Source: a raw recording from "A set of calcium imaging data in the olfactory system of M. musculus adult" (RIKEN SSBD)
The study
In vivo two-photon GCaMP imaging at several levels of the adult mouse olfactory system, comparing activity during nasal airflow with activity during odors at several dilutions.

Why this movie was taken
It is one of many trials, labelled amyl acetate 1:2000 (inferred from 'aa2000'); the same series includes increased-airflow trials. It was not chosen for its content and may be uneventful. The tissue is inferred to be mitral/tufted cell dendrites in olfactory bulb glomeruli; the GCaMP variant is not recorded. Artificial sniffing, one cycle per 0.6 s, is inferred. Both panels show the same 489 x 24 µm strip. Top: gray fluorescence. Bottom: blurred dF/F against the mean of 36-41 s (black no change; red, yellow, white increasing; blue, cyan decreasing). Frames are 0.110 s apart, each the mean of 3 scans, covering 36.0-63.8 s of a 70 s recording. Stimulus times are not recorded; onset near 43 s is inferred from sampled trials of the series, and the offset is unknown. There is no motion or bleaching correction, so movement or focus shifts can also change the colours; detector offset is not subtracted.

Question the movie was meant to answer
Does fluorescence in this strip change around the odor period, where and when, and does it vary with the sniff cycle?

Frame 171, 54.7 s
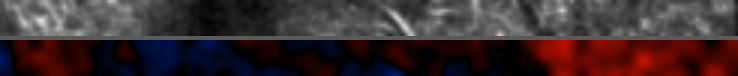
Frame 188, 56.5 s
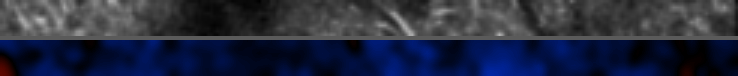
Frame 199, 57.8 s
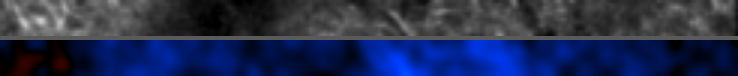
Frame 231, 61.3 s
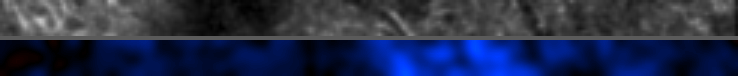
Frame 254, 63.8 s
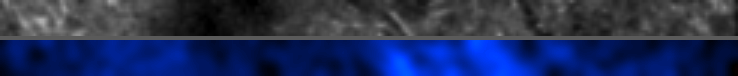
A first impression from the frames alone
After the odor, only the unit that was both airflow-driven and odor-driven sinks deeply. Seen: the central tufts fall to about 17-23% below the pre-odor mean and stay there to the end. The tufts beside the dim stretch (first peaks above 30%) and the far patch (raised almost throughout the odor) go only weakly low, so the undershoot does not simply follow response size or duration. Before the odor the central tufts had a clear 0.60 s rhythm, whereas those two regions had only a weak one. The inner first patch had the rhythm but no odor response, and it keeps most of its beat. Inference: strong odor drive may remove ongoing airflow-driven tone, so that only a glomerulus with tone to lose can undershoot. Sensory adaptation or lasting presynaptic inhibition could do this. Each category is one region in one trial, so this is a hypothesis about a conjunction, and a local focus change remains possible.

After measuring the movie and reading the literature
Odor leaves one smell unit dim and unrhythmic
In one recording, after about 12 seconds of a smell, one patch of the mouse smell centre became dimmer than before and lost most of its beat with airflow, while a milder dip also followed extra airflow without a labelled odor; the cause is untested.

The claim rests on one territory of about five in one odor trial. No blank, repeat odor trial, stopped-sniffing trial or sensory-terminal recording was available, so cause and mechanism are untested.

In this strip of presumed mitral/tufted dendrites, several territories respond to amyl acetate, but one differs after the stimulus ends. The central tufts rise to 44%, decay during the odor, cross below baseline at about 56 s and settle at -19% until the end. The far patch (peak 39%) ends at -8.5%, the tufts beside the dim stretch (peak 34%) at -5%, and the inner first patch, which was not excited, at -8%. Against the last pre-odor seconds the central drop is 18.0% with a tight interval. The reader's description is right, with the qualification that weak dimming is strip-wide.

The dip comes with loss of the airflow beat. Before the odor the central tufts and inner first patch beat equally. Afterwards the central beat falls to 0.27 of its earlier size, while the first patch keeps 0.74. That ratio does not depend on detector offset, and averaging leaves 5.5 samples per sniff. The percentage depth does depend on offset, but in absolute gray units the central loss is still the largest. The image shifts by no more than 0.1 px and the neighbouring far patch keeps its structure. A local focus change is unlikely but not excluded, because the pixels that dim most are the brightest as well as the most rhythmic (both 0.93).

The proposed rule, that a unit needs tone and drive to undershoot, is only partly supported. After increased airflow the inner first patch had both, yet ended no lower than after an odor that did not excite it. The far patch loses more brightness relative to its small beat than the central tufts do. Beat and response together fit depth well in the odor trial, but their product adds nothing, and in the airflow trial response adds nothing to beat. After airflow the central dip (-11%) is not separable from the first patch (-8.5%). The central-minus-first-patch gap grows by 0.116 after odor and 0.020 after airflow. Mean drive was also larger with odor, so amount and kind of drive are confounded.

My inference is receptor-level adaptation or lasting presynaptic inhibition in the odor-driven unit, with afterhyperpolarization as main rival. The nearest opened paper reports mitral/tufted calcium below baseline with loss of glutamate input. What remains new is the post-odor loss of both brightness and airflow beat in an excited unit. The probable source, Iwata et al. 2017, could not be opened. This is a sound observation and a modest lead.

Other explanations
(1) Undershoot of this unit after any strong drive: intrinsic afterhyperpolarization, recurrent inhibition, or simply higher basal calcium. About 15%. For: a dip also follows airflow, with a similar spatial map (0.86), and mean drive was larger in the odor trial (20% v 12%), so amount and kind of drive are confounded. Against: after airflow central is not clearly deeper than the inner first patch.

(2) Inhibition from other units or centrifugal input. About 10%. For: a small dip near 56-57 s across the strip, and a quarter of the beat lost even in the non-excited patch. Against: the large loss is confined to one territory.

(3) Local focus or movement. About 5%. Against: no lateral shift, sharp border with unchanged neighbour, timing tied to stimulus end. Not excluded by: lower central sharpness and the 0.93 brightness correlation.

(4) Bleaching, drift or offset. About 3% for the deep dip: it is abrupt, local and comes with beat loss, whose ratio does not depend on offset. These can explain part of the weak strip-wide dip and make its exact depth unreliable.

(5) Lower delivered airflow after the stimulus. Rejected as sole cause, since the inner first patch keeps 74% of its beat; a small fall may contribute.

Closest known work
Nearest opened: PMC8059884 (passages). Mitral/tufted calcium suppression in glomeruli was sparse and often accompanied by glutamate below baseline, possibly from OSN adaptation, receptor-level inhibition or reduced external tufted drive. Same: calcium below baseline by loss of drive. Left as new: the dip follows excitation in the same unit, outlasts the odor by about 8 s and takes the airflow beat with it.

PMC4585128 (passages opened): glomerular responses reduced for minutes after 30 s odor; the title ascribes this to reduced peripheral input. Same: lasting after-effect of long odor. Different: test responses, not baseline or beat, in the passages read.

PMC13116878 (passages opened): basal glomerular calcium depends partly on nasal airflow and OSN firing. Same: there is basal tone to lose. Different: no seconds-scale post-odor dip in the passages read.

PMC7378796 (passages opened): sniff-locking of OSN and mitral/tufted GCaMP signals. No post-odor loss in the passages read.

PMC3610170 (passages opened): glomerular GCaMP2 responses habituate across sniffs; no undershoot in the passages read.

PMC4672005, PMC8127944, PMC8369031, passages opened: nothing matching. PMC4463813 (abstract only): mitral cell afterhyperpolarization, relevant to rival 1.

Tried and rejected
- Focus or movement: registration, sharpness and structure by region; not supported, not fully excluded.
- Repeated frames: none. Aliasing by three-scan averaging: no, 5.5 samples per sniff.
- Offset: repeated on the gray panel; central stays largest in absolute loss and deepest in dF/F in the odor trial. In the airflow trial the dark stretch reads deepest (-37% v -18%), so percentage depth there is unreliable.
- Bleaching: cannot make a local step with beat loss; may add to the strip-wide dip.
- Undershoot from response size or beat alone: R2 0.31 and 0.45.
- Multiplicative conjunction: no gain over the additive model; too few units to decide.
- My earlier statement that central is deepest in both trials: withdrawn for airflow, as intervals overlap.

